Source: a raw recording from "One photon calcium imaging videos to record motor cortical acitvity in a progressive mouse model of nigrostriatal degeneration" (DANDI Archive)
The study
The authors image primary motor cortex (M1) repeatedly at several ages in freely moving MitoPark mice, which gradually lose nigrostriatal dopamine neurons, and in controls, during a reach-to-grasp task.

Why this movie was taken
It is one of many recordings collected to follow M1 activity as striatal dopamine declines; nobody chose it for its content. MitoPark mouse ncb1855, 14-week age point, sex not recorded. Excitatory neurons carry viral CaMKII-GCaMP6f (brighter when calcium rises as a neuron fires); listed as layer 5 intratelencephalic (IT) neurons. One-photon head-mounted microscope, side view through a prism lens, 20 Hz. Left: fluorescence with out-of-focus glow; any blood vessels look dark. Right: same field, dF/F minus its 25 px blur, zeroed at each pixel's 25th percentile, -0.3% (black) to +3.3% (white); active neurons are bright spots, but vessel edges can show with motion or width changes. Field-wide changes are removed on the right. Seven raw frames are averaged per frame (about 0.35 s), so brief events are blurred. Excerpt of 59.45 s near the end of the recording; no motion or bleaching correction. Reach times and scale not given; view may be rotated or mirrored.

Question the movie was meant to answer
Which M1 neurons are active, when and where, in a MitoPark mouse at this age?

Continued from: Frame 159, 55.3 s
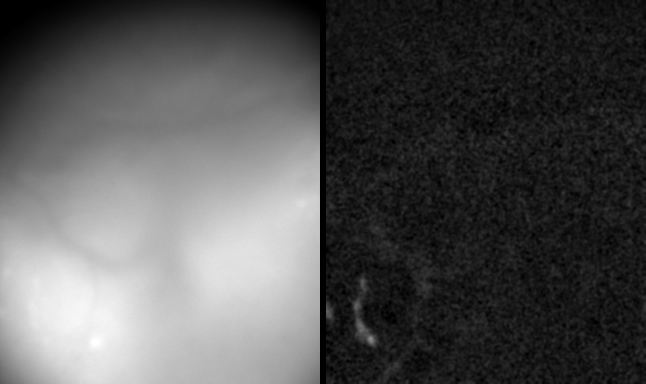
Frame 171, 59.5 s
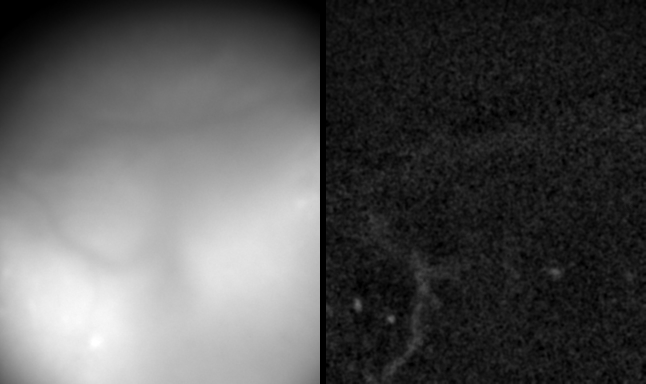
Three well-separated neurons fire in overlapping bursts as the excerpt ends. The arc at the field edge collapses by 56.0 s, leaving the compact source that formed one of its lobes. This neuron rises again to 57.4 s and stays put. The repeat burster nearby and the distant neuron across the field then rise together: both jump at 58.1 s and peak at 58.4 s, the distant one after a weak earlier signal. All three fade by 59.5 s, as spiking slows and calcium clears. A common input could time the last two, which were also both active around 47.6 s, but the third cell leads them and a few coincidences do not prove shared drive.

The vessel branch brightens along its length, most clearly by 57.4 s, and remains visible. Its branching shape and persistence favour narrowing or fewer red cells over dendritic calcium, and the picture is nearly still, so tissue shift is an unlikely cause. Over this minute, M1 activity was sparse and changing in membership, with several cells firing more than once, but its relation to dopamine loss or reaching cannot be judged here.

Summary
Layer 5 IT neurons, as listed, report recent spiking through GCaMP6f: calcium enters as they fire, then the signal clears. Activity was sparse, its membership kept changing, and many cells fired more than once. Two neighbours dominated from 0 to about 6 s. One fell quiet by about 9 s, while its heavily labelled partner wound down until about 16 s. Three cells near the field edge fired around 10.5 to 12 s, a local group peaked near 17 s and was silent by 20.6 s, and another switched on around 25.5 to 26.9 s. The quietest stretch came near 31.5 to 32.5 s.

From 37.1 to 41.3 s the quiet member of the first pair fired strongly again, in repeated bursts. A repeat burster and a distant cell led from 41 to 48 s, then a strong cell at the field edge and two neighbours led from 48 to 55 s. Three separated cells overlapped at about 58 s. Vessel-linked bands came and went with tissue shift, while one thin vessel branch changed on its own course.

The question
The movie answers this partly. Which, where: active neurons cluster in the brighter tissue around the thin branching vessel, with fewer across the field; the dimmer part shows no convincing cells, though weak light, labelling or focus could hide them. The 0.0 and 37.8 s frames show the strongest neuron firing twice, 12.2 and 27.6 s show different far-side sites, and 59.5 s shows weak signals at two sites active at 0.0 s. When: most bursts last about a second or less, some several seconds. Elongated sources near the edge behave like neurons blurred by the lens: they decay like calcium signals and do not follow tissue movement. Dim spots, other edge streaks and vessel signals remain uncertain, and averaging hides spike timing. Without reach times, matched controls or other ages analysed alongside, links to movement or dopamine loss cannot be judged.

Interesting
1. One vessel branch alternates near its take-off: dark at 27.6 s, bright at 33.9 to 39.9 s, dark at 42.3 to 43.7 s, and bright along its length at 57.4 to 59.5 s. The bright phase starts at the take-off and reaches down the branch within about 0.35 s, while its dark raw line fades and tissue shift does not account for it. I am confident it is vascular. So fast a start suits a stretch with few red cells, such as a brief flow interruption (capillary flow is known to stall for seconds or longer in awake mice [PMC12340613]), but narrowing is not excluded. Intravascular dye would test it.

2. Neurons fall silent for tens of seconds, then return at the same sites: the strongest cell at 0 and 37.8 s, one near the edge at 6.6 and 39.2 s, another at 5.2, 18.5 and 33.6 s, and the repeat burster at 0, 16.8, 41.3, 47.2 and 58.4 s. They may be selectively driven by particular movements. The recurrence is likely real; its cause is a guess. Register cells across the session and align them to behaviour video.

3. The heavily labelled neuron fades with a time constant of about 4 s between 9 and 16 s, against about 2 s for its partner and 0.6 to 1 s after the briefest bursts, and it stays bright in raw fluorescence. It could have prolonged firing, calcium buffering by excess indicator, or poor health. The edge cell at 50 s fades almost as slowly, about 3.5 s, so heavy labelling is not clearly the reason. I have low confidence in choosing. Compare decay with expression across cells, check nuclear filling in histology, and record spikes.

